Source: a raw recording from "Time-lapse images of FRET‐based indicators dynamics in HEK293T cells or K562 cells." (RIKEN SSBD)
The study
Clustered protocadherins are cell-surface adhesion proteins involved in neuronal self-recognition. Separately transfected HEK293T populations carrying a FRET donor or acceptor in the protocadherin ectodomain were mixed and imaged live 24 h later by confocal microscopy. The collection compares original with optimized linkers, and matched with mismatched protocadherin pairs.

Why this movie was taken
It is one recording of the matched pair with optimized linkers. One population expresses mouse γB2 with mTurquoise2 (donor) in EC1, the other γB2 with Venus (acceptor) in EC5; both lack the intracellular domain. Both panels show the same 27.6 x 7.2 µm field at a cell-cell contact: top, cyan, donor (405 nm excitation); bottom, yellow, acceptor excited directly at 515 nm, not a FRET channel. There are 60 frames, about 1.03 s apart, from 0 to 60.9 s. Between frames 10 (9.3 s) and 11 (10.3 s) a full-power 515 nm pulse was aimed at an undrawn circle 2.8 µm wide, about 74% from the left and 44% from the top of each panel, to bleach Venus. In this assay, donor brightening there would indicate FRET. Single plane, 60x, lightly smoothed, enlarged 3x (0.046 µm per pixel), fixed contrast per channel, no drift or fading correction.

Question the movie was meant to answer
Does the donor or acceptor signal change at the contact after the bleaching pulse, and if so, where and for how long?

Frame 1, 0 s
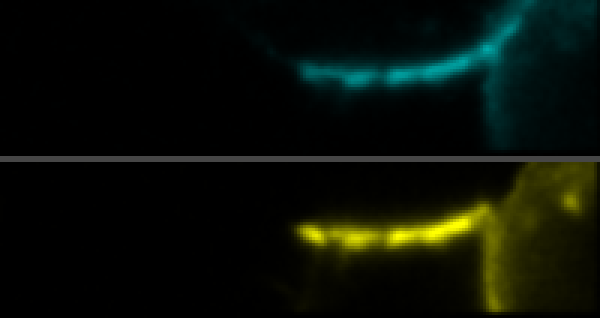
Two HEK293T cells are held together by γB2 protocadherins, which bind homophilically across the gap between their membranes. In clustered protocadherins generally, partners pair antiparallel through EC1-EC4, so EC1 of one molecule lies near EC4 of the other (PMC5106212). This should bring mTurquoise2 in EC1 close to Venus in the opposing EC5, while cis contacts near the membrane help assemble the pairs into lattices (PMC8901172). Without intracellular domains, adhesion here rests on the rest of the protein.

The upper cell probably supplies the donor and the lower cell the acceptor, because each protein continues faintly along that cell's own free membrane. Both proteins are strongly enriched where the cells meet, in matching patches separated by dimmer gaps, as expected if trans binding traps them there. A third cell abuts one end of the contact. It carries diffuse Venus and a bright internal spot, perhaps protein in secretory or endosomal compartments. Its border with the lower cell is lined by Venus and, more weakly, by mTurquoise2, so some donor protein probably sits in that membrane too; which cell it belongs to is unclear.

This is the resting state before bleaching. Co-enrichment shows that the proteins share the contact, but not that they exchange energy. The pulse is aimed at the contact segment nearest the third cell: donor brightening there would indicate FRET, and Venus recovery would report how readily γB2 exchanges.

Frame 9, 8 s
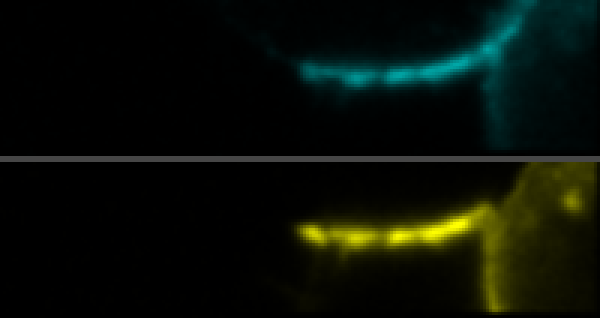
The contact holds steady over these eight seconds: the γB2 patches keep their places and the gaps between them stay open in both the mTurquoise2 and Venus signals. The adhesive assemblies are therefore stable at the micrometre scale, consistent with trans-bound γB2 being held in place. Stationary patches do not show that the molecules are immobile, because individual γB2 proteins could swap in and out without changing a patch's outline. Only the bleach can test that.

Venus dims by about 5% along the whole contact, while mTurquoise2 stays about the same. With no change in patch shape or spread into neighbouring membrane, this is more likely slow photobleaching by the imaging light than loss of γB2. The third cell's internal Venus spot also persists.

This gives a nearly flat donor baseline and a gently falling acceptor one, so a sharp, local change after the pulse should stand out.

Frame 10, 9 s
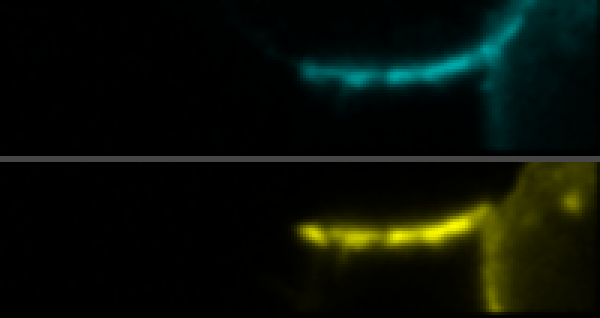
The contact did not visibly change in this last second before the pulse. The γB2 assemblies keep the same patches and gaps in both mTurquoise2 and Venus, and small brightness differences along the contact and the third cell's edge are no larger than frame-to-frame flicker. This fits a contact held by many trans bonds, though one second is too short to reveal slow exchange of molecules.

This is therefore the reference state for the bleach. The pulse is aimed at the bright stretch of contact just short of the third cell, where mTurquoise2 and Venus are both abundant. The patches farther along the same contact should escape most of the light and can serve as an internal control. If energy transfer is occurring across the trans pairs, donor brightening should be confined to the stretch that loses Venus, while a change along the whole contact would suggest focus shift or cell movement instead.

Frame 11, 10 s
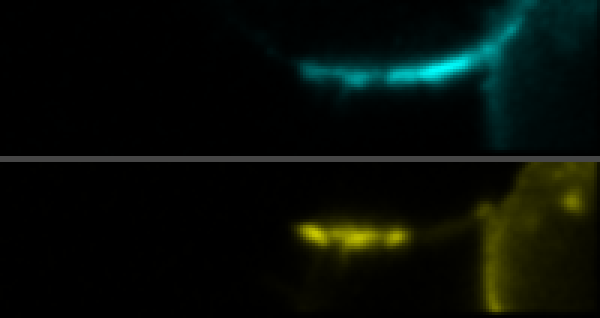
The mTurquoise2 donors have lost their energy acceptors and now emit more light themselves, which is the signature of FRET across the contact. The pulse destroyed nearly all the Venus fluorescence in the stretch just short of the third cell, leaving a faint trace, and within the same one-second step mTurquoise2 brightened sharply there. The γB2 proteins themselves have probably stayed put: the contact keeps its line, and the donor patches farther along barely change, which argues against a focus shift or cell movement.

The patch at the bleach border lost part of its Venus and gained a little donor signal, as expected if donor brightness tracks acceptor loss. Because the two fluorophores were expressed in separate populations, this supports trans-bound γB2 holding EC1 within FRET range, usually under 10 nm, of the opposing EC5. Bleached Venus can sometimes convert to a cyan-emitting form, an alternative this movie alone cannot exclude; non-binding pairs would test it.

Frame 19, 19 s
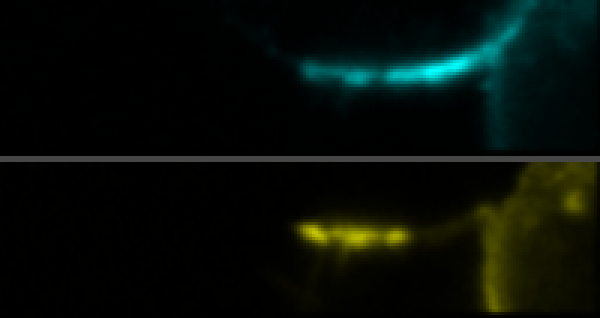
The γB2 molecules exchange little in the nine seconds after the pulse: unbleached Venus has not refilled the bleached stretch, and mTurquoise2 there stays bright. The faint Venus trace rises only from about 9% to 11% of its earlier level, within two seconds, and then stops, while its border with the spared patch stays sharp. So early and small a return could be a minor mobile fraction or Venus leaving a reversible dark state. Membrane proteins diffusing freely at, say, 0.1 µm²/s would spread about a micrometre in this time and blur that border, so most γB2 is probably held by trans bonds and cis lattice contacts. With no intracellular domain, this retention does not need binding through the protein's own tail.

The lasting donor gain fits this: unquenched donors keep facing bleached acceptors, and they show no fading under the imaging light. The persistence does not by itself exclude photoconverted Venus, which could also remain trapped.

Venus dims gradually in the spared patches and along the third cell's edge without changing their outlines, which supports continued bleaching by the imaging light rather than γB2 leaving to fill the gap.

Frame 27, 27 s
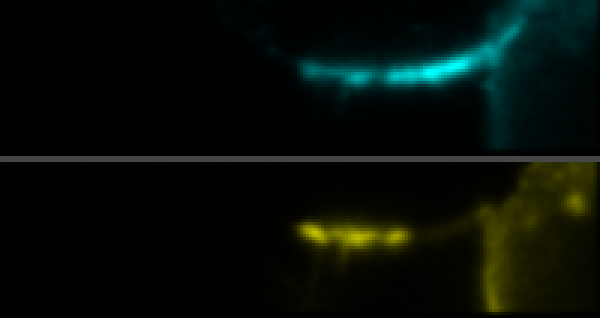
The γB2 assembly remains locked in place 17 seconds after the pulse. The faint Venus trace in the bleached stretch has not grown; it now fades in step with the spared patches, so no appreciable fresh γB2 is arriving. mTurquoise2 there stays as bright as just after the pulse.

Two routes of refilling therefore look slow. γB2 sliding along the contact would blur the border with the spared patch, which is still sharp. Unbound γB2 arriving from the lower cell's free membrane would brighten the whole stretch evenly, and it does not. Probably bleached molecules still occupy most of the binding sites, and the free pool is small. Fast unbinding and rebinding within the lattice remains possible, because a molecule that re-pairs nearby would leave both signals unchanged.

Spared Venus patches dim only slightly, in keeping with imaging bleaching.

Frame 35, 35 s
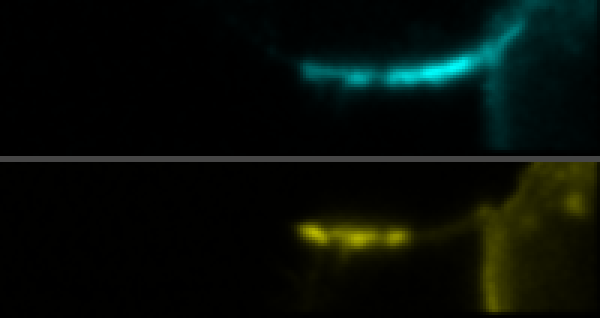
The γB2 contact stays locked 25 seconds after the pulse, which tightens the limit on its mobility. Even at an effective diffusion of only 0.01 µm²/s, γB2 would spread roughly 0.7 µm in this time and visibly soften the edge of the bleached stretch. Venus still stops abruptly there, and the faint trace beyond has not grown, so most γB2 probably moves more slowly still, held by trans and cis bonds.

mTurquoise2 in that stretch remains as bright as before when the contact's slight movement is followed. Refilling with fluorescent acceptors would dim the donor while Venus rose, and neither happens. The donor also does not fall in the spared patches, so the imaging light bleaches it little. Spared Venus, by contrast, loses about 8% over this interval without changing shape.

The third cell's internal Venus spot dims progressively over these eight seconds, by about 15%, roughly twice as much as the spared patches. A vesicle or endosome shifting partly out of the focal plane would explain the extra loss, but the movie cannot establish it.

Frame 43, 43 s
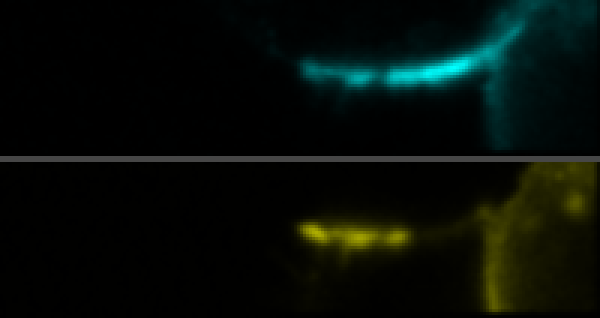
The γB2 contact still shows no measurable exchange 33 seconds after the pulse. Venus continues to end abruptly at the bleach border, the faint trace beyond it has not grown, and mTurquoise2 in the bleached stretch remains bright. If spreading of a few tenths of a micrometre would be visible here, most γB2 probably has an effective mobility of only a few thousandths of a µm²/s or less. A small mobile fraction could still go unnoticed.

The spared Venus patches fade slightly further without changing shape, and have now lost about 17% since the pulse. Slow acceptor loss there should also release some donor from quenching, and mTurquoise2 in those patches has indeed risen by roughly 6-8% over the same time. This gradual gain is about what the energy transfer inferred from the bleached stretch would predict, so the spared contact probably reports the same FRET.

The third cell's internal Venus spot is still present but has not regained its earlier brightness; after its decline it is now nearly level.

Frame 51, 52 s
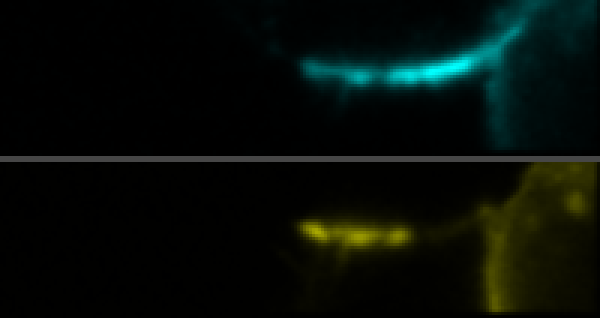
The γB2 contact remains locked 42 seconds after the pulse, but its membranes are not entirely still. The far spared end slides about 0.1 µm toward the donor cell, with its patches moving together. A thin process, present since the start and projecting from the spared contact toward the lower cell, becomes somewhat more distinct in mTurquoise2, while its Venus contrast stays about the same. Signal from both proteins suggests that the two cells' membranes run together there, perhaps a filopodium or fold held by trans-bound γB2. A small tilt or focus change is as likely as growth, and slow loss of quenching Venus may add to the donor signal.

In the bleached stretch, mTurquoise2 stays bright and no more uneven than before. Venus still ends sharply at the bleach border, and its faint trace shows no recovery. Spared Venus patches fade a little further, consistent with continued imaging bleaching.

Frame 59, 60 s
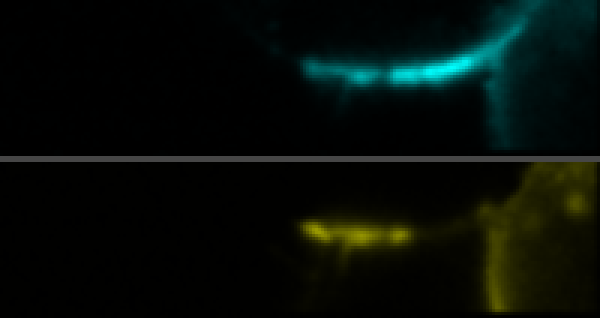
The γB2 assembly stays locked 50 seconds after the pulse. The faint Venus trace in the bleached stretch has not recovered, the border with the spared patch remains abrupt, and mTurquoise2 there is still as bright as just after the pulse. Unquenched donors therefore probably still face bleached acceptors, held by trans and cis bonds that need no intracellular domain. Rapid local re-pairing would remain invisible.

The spared patches change slowly in the opposite senses: Venus has lost nearly a quarter since the pulse, while mTurquoise2 has gained about a tenth. This fits imaging light gradually bleaching acceptors and releasing their donors, so donor brightness again follows acceptor loss. The thin process beside the spared contact persists in both signals without clearly lengthening.

In the bleached stretch the donor gain is thus local, immediate and sustained, as FRET between trans-bound γB2 predicts. Photoconverted Venus remains an alternative that needs a non-binding or acceptor-only control.

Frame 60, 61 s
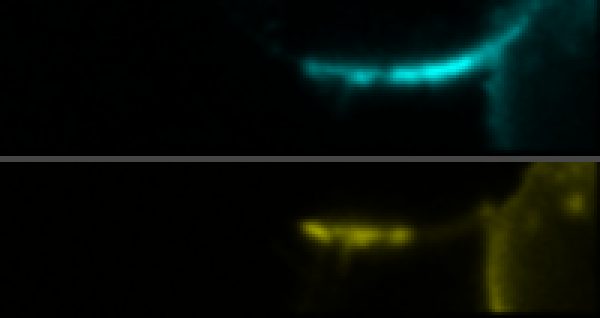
The γB2 contact did not visibly change in this last second. Venus still stops abruptly at the bleach border with only the faint trace beyond it, and mTurquoise2 stays bright across the bleached stretch. Small differences along the donor contact and in the thin process beside it are no larger than frame-to-frame flicker.

The large donor rise, by about half, therefore came only where the pulse destroyed Venus, within one frame, and lasted for the remaining 51 seconds. The spared patches gained donor signal only slowly, as their Venus faded. This is best explained by γB2 pairs that bring EC1 within FRET range of the opposing EC5 and are held in an assembly that exchanges too little to restore fluorescent acceptors. The brightest donor core lies near the top of the display range but is almost entirely unclipped, so the absence of a net fade is real. Photoconverted Venus still needs a separate control, and a slower exchange over minutes remains untested.

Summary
Clustered protocadherins bind homophilically across cell contacts. Here two HEK293T cells, probably donor above and acceptor below, concentrate γB2 where they meet, in matching mTurquoise2 and Venus patches. From 0 to 9.3 s the patches kept their places while Venus dimmed about 5%, probably through imaging bleaching. The pulse then removed about 90% of Venus fluorescence from the contact stretch nearest the third cell. By 10.3 s mTurquoise2 had brightened there by about half, as expected when donors lose acceptors a few nanometres away in the opposing cell's molecules. Donor in the more distant spared patches barely changed at that step.

From 10.3 to 60.9 s, Venus did not refill the stretch beyond a return of about 2% of its earlier level in the first two seconds. Its border with the spared patch stayed sharp, and donor remained bright. γB2 is therefore probably retained by trans bonds and cis contacts, without needing its intracellular domain. Rapid local re-pairing would be invisible. Spared Venus faded by nearly a quarter after the pulse while donor in the same patches rose by about a tenth, as slow acceptor bleaching should release donors. A thin process beside the contact, present from the start, became somewhat more distinct in donor by 52 s.

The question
Yes, both signals change. Comparing 9.3 s with 10.3 s, Venus falls to a faint trace and mTurquoise2 rises by about half in the same stretch, implying that roughly a third of donor emission was being quenched. At the bleach border, partial Venus loss accompanies a smaller donor gain; farther along, donor barely changes at once and rises only slowly as Venus fades. Both pulse-induced changes persist for the remaining 51 s, to the end of the recording, with no net fade of the donor.

The movie answers where and when clearly, but the full duration only partly, since recording stops first. It strongly supports FRET. Photoconverted Venus is an unlikely main cause: in two recordings pairing γB2 with a γB2γA3 chimera, a similar bleach at Venus-bearing membrane with little donor leaves almost no lasting donor-channel gain. Those sites are not donor-rich contacts, so they test photoconversion rather than binding specificity.

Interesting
1. Venus does not refill the bleached stretch. γB2 may form a nearly immobile lattice through its remaining domains; the related γB4 forms ordered zigzag arrays between cells when its intracellular domain is removed (PMC11830823). Confidence in little exchange is fairly high; in the lattice, moderate. Longer recovery recordings of cis-interface mutants, alongside bleaching of free membrane, would test this.

2. Gaps between the γB2 patches persist, and donor and acceptor share them. Assemblies may be separate islands that do not merge within a minute, or the membranes may curve out of the focal plane. The pattern is clear, its cause uncertain. Three-dimensional super-resolution imaging with a membrane dye would distinguish these.

3. The third cell's edge facing the donor cell lacks strong Venus enrichment, although donor signal continues along it. A thin Venus rim only about 1.2 times brighter than the interior is there from the start and does not strengthen, although the edge shifts by about 0.3 µm, mostly in the first half-minute. The third cell's Venus may be largely intracellular, or little of its γB2 may bind the donor cell's. Confidence is low. Surface labelling and longer z-stack recordings, with bleaching at this edge, would test it.

